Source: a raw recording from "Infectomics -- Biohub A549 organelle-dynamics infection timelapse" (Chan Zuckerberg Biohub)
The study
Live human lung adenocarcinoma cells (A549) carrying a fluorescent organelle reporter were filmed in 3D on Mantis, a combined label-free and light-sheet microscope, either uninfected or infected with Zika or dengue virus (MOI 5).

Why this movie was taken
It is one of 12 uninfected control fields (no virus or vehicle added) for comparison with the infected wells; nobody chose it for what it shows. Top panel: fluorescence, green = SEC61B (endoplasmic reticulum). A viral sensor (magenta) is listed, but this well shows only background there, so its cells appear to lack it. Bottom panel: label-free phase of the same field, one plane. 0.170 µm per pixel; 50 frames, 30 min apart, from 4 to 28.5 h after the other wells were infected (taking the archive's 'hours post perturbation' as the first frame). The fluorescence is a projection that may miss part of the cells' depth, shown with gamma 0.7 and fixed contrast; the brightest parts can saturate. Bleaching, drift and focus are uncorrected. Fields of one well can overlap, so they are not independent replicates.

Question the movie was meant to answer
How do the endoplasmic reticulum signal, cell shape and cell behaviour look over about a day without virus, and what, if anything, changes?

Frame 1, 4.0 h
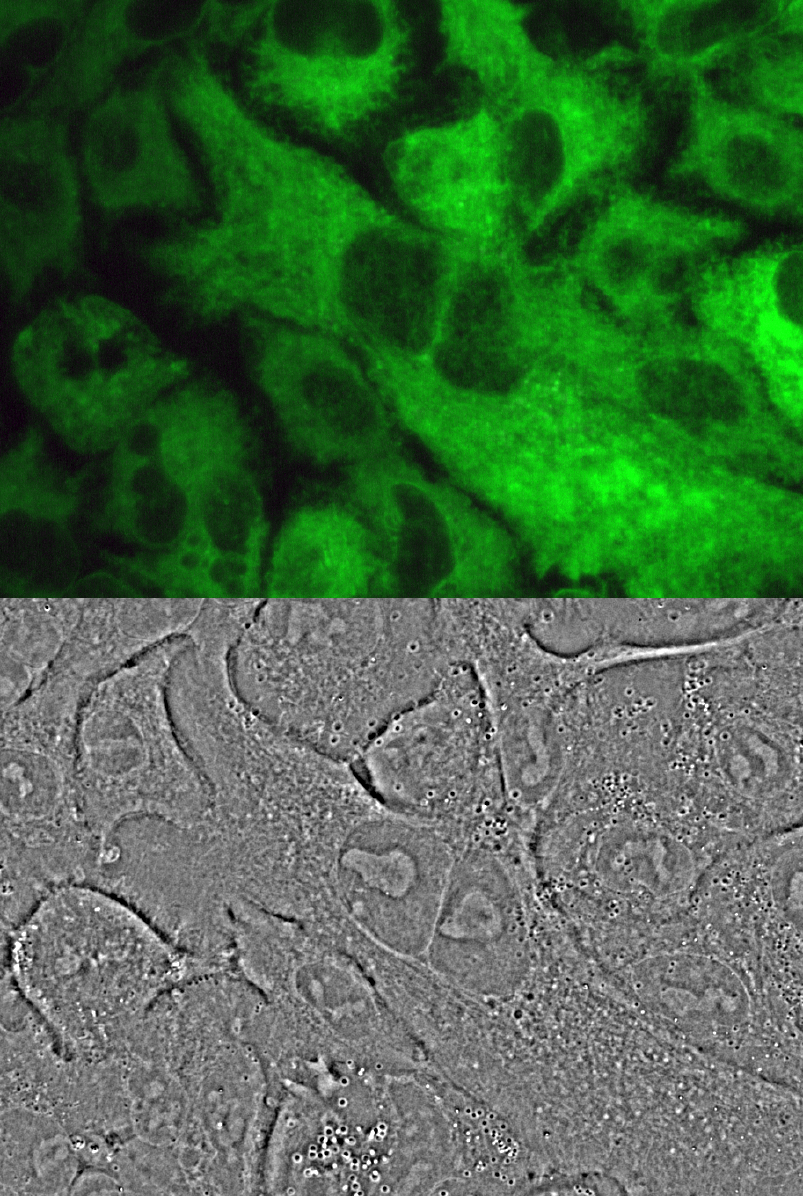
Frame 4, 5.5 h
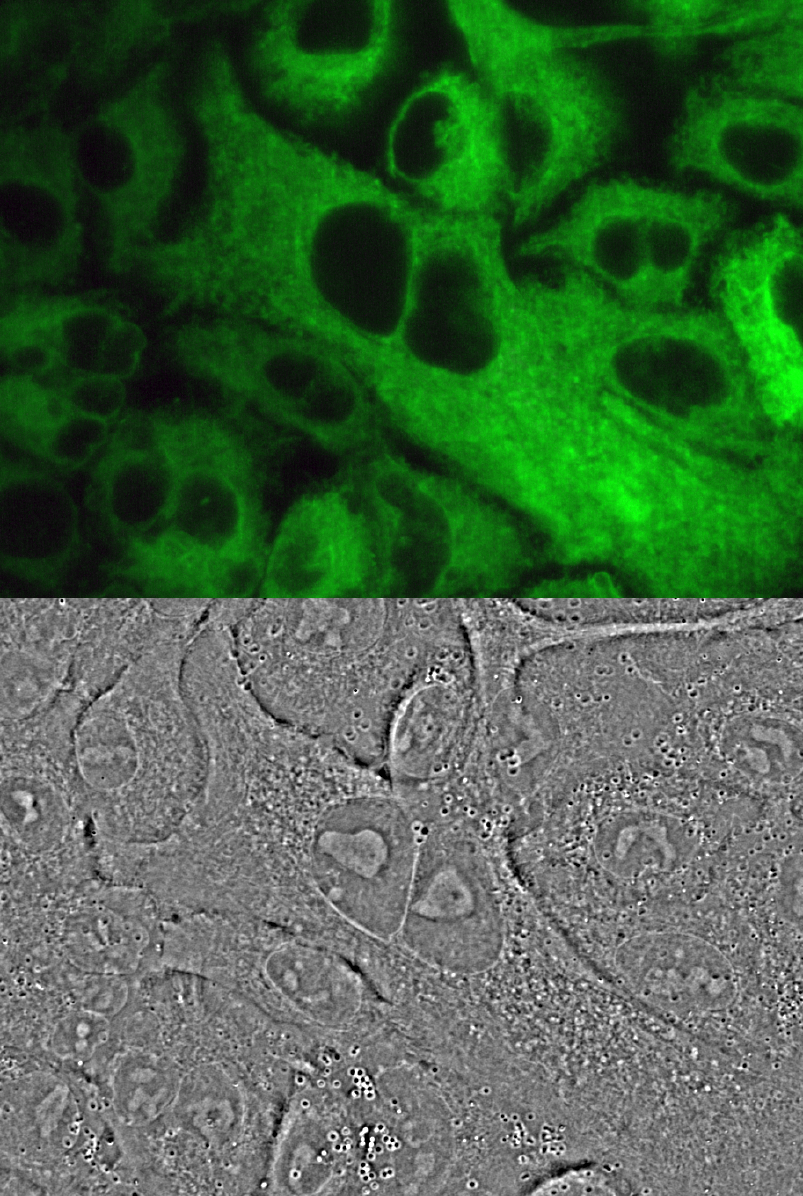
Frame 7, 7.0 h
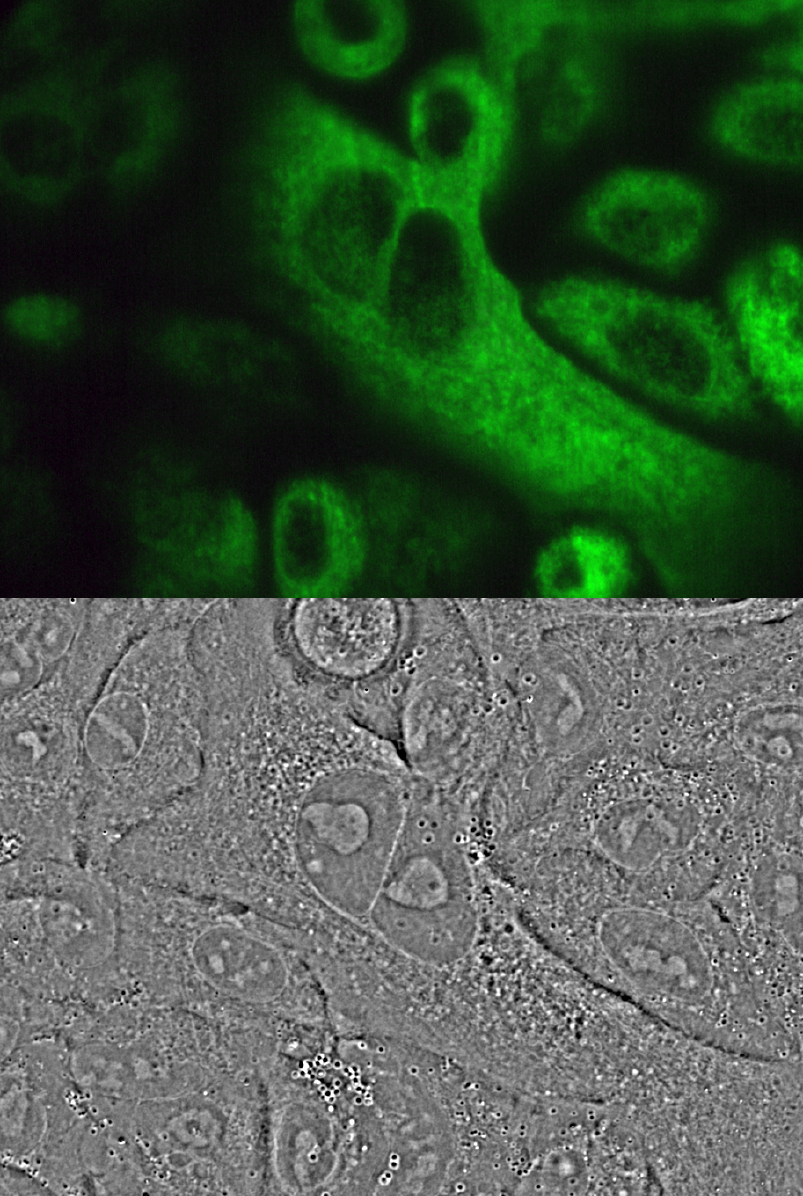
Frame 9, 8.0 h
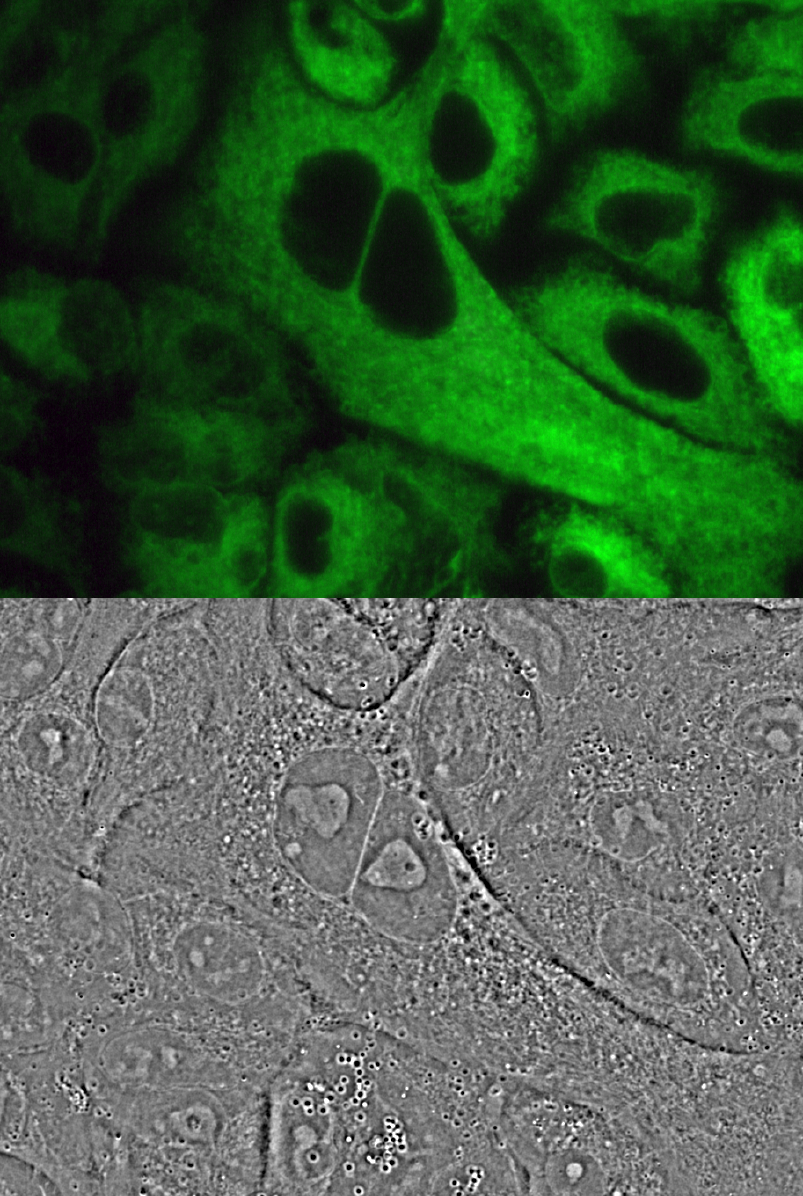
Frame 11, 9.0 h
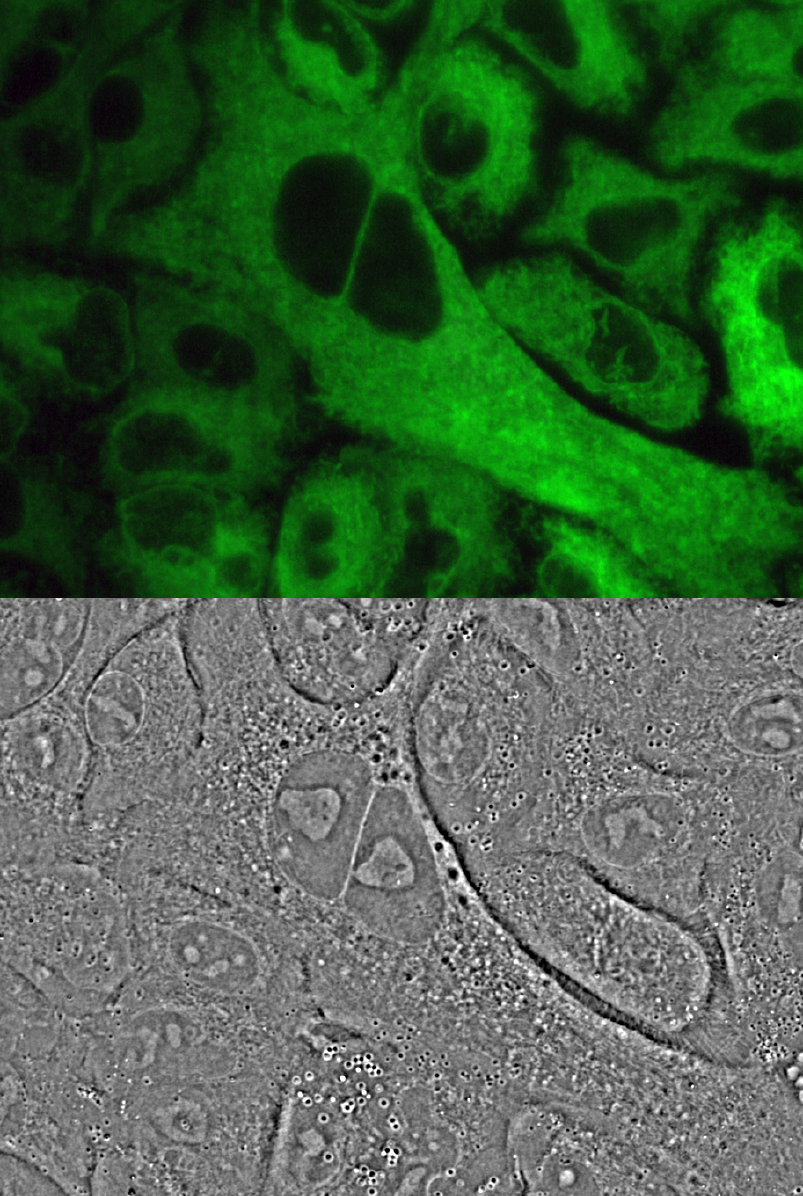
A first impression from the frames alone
Two abutting nuclei move and turn as a locked pair for 24.5 h without division or fusion. The frames show two nuclei sharing one ER-filled cytoplasm, separated only by a thin SEC61B line from 4 to 28.5 h. They travel together toward the lower arm until about 15.5 h and then mostly away from it. Their flat interface also seems to tilt by some tens of degrees, mainly after about 18 h. At least eight neighbouring cells divide meanwhile. Known from other work: binucleate cells can arise by failed cytokinesis or fusion, and may or may not arrest. Inference: the outer envelopes or surrounding cytoskeleton are physically coupled, so force on one nucleus moves both. The persistent flat contact without fusion is the least explained part.

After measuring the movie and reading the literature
Two touching nuclei travel together but shift past
In one uninfected human lung cancer cell (1 of 1 measured in detail), two large nuclei stayed pressed flat against each other for 24.5 hours and moved through the cell together, yet in the image plane they were not locked: their positions along the shared face shifted by about 10 micrometres as they turned.

First the limits. Everything measured here concerns one cell (1 of 1). No z-stack, membrane dye, DNA marker or cytoskeletal perturbation is available, so true 3D sliding, one-cell identity, arrest and mechanism are untested. The phase panel is one plane and the fluorescence is a partial projection; tilt or rolling of nuclei out of the plane could produce part of the apparent shift. Frames are unaveraged and none is repeated; 30-min sampling hides faster motion.

The centre of this uninfected field holds a large A549 cell with two large nuclei. They appear pressed together along a straight line from first to last frame. ER signal surrounds both, and no cell edge is seen crossing between them, so a binucleate cell is the natural reading.

The shared travel is real. Nucleolus tracks have a step correlation of 0.95 and a distance of 16.8 +/- 0.9 µm. Neighbouring nuclei moved relative to this pair by 2.1 µm or more per half hour, against 0.69 µm within the pair; four of seven neighbour tracks were poor, but the three cleaner ones agree. Field drift does not explain the coupling.

'Locked' holds only early. In frames 3-14 the centre line turned 18° and the interface 23°, almost rigidly. Later it fails: between frames 21-28 and 41-50 the interface and a landmark in nucleus A turned about 26°, while the centre line stayed at 38°. The offset along the interface ranged from 8.7 to -2.6 µm, and outline centroids agreed (r=0.98). Most of this fell around 17.5-20.5 h, where green focus was partly poor and phase nucleoli carry the evidence. Nucleus B's template turned about 13° more than the interface, which may be rolling or tracking error. Change of nuclear shape contributes.

Elsewhere, adjacent nuclei travelling together were seen in 3 of 5 movies opened, but a flat contact held for the whole film in none, and slip was not measured. In one field of the same well the contact narrowed and granules entered the gap (by eye); in well B4 step correlation was only 0.70/0.49.

The first reader's inference of physical coupling is half right. Something keeps the nuclei together; a fixed envelope link fits the later shift poorly, and confinement by surrounding cytoplasm fits better, but this is inference. No division occurred in 24.5 h; arrest is not shown, and binucleate human fibroblasts need not arrest.

No paper accompanies the record. The nearest paper opened, PMC10848534, reports nuclei interacting for hours in induced stem cells, without rotation or slip in the passages read. What is left as possibly new is a measured in-plane shift in one cell: modest.

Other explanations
(1) Apparent slip is mainly nuclear deformation or 3D tilt/rolling: about 20%. For: B changes from teardrop to oval; phase is one plane and the fluorescence projection is partial. Against: nucleoli and outline centroids agree (r=0.98) and a spot inside A turns with the interface (r=0.92). A z-stack would decide and is not available.
(2) Envelopes tethered as a fixed pair (first reader's stronger option): about 10%. For: contact for 24.5 h, near-rigid turn in frames 3-14. Against: later offset change. A fluid or re-forming tether is not excluded.
(3) Two apposed mononucleate cells: about 5%. Against: one thin SEC61B line between nuclei and apparently continuous cytoplasm; a membrane dye is missing.
(4) Field drift explains the shared travel: rejected for A-B coupling, because neighbours do not share it; it does affect absolute paths.
(5) Repeated or spliced frames: rejected, every frame differs.
Origin by failed cytokinesis or by fusion cannot be told: the cell was binucleate at frame 1.

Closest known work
Nearest opened: PMC10848534 (passages), time-lapse of human bone-marrow stromal cells under neural induction; nuclei move within the cell and interact with nuclei of other cells for several hours; mentions two nuclei joined by a bridge. Same: moving nuclei in prolonged contact. Differs: induced stem cells, contact between cells, no rotation or slip measurement in the passages read.
PMC554097 (opened, passages): binucleate human fibroblasts need not arrest in G1. Same: fate of binucleate cells. Differs: no nuclear contact dynamics in the passages read.
Abstract only: PMC6199859, staurosporine makes large polynucleate A549 cells that can rest for two months; PMC9332840, review of senescent multinucleated cells; PMC6412785, multinucleated Xenopus cells.
Left as possibly new: the measured in-plane shift between touching nuclei in 1 cell. Ten keyword searches of open titles and abstracts cannot show that it is unpublished. Rotation of interphase nuclei is general knowledge; my search returned no paper on it.

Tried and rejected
Automatic tracking in other3 failed: both tracks merged on one nucleolus (distance 0.2-0.5 µm), so those numbers are discarded. Green areas from poorly focused frames (1-3, 7, 8, 26, 27, 30-32, 37, 38) were dropped. Patch-based drift correction has wide spread (IQR often 5-15 px per step), so absolute paths are approximate. The first centroid-nucleolus correlation was undefined (one missing segmentation) and was recomputed on 38 frames. Intensity profiles beyond the interface ends often fall in a nucleus or outside the contact and were not used as a membrane test. Nuclear growth: no consistent trend. Tests needed but not possible here: 3D tilt or slip from z-stacks, membrane continuity, DNA content or cell-cycle state, cytoskeletal perturbation. Slip in other binucleate cells was not measured before the call limit.

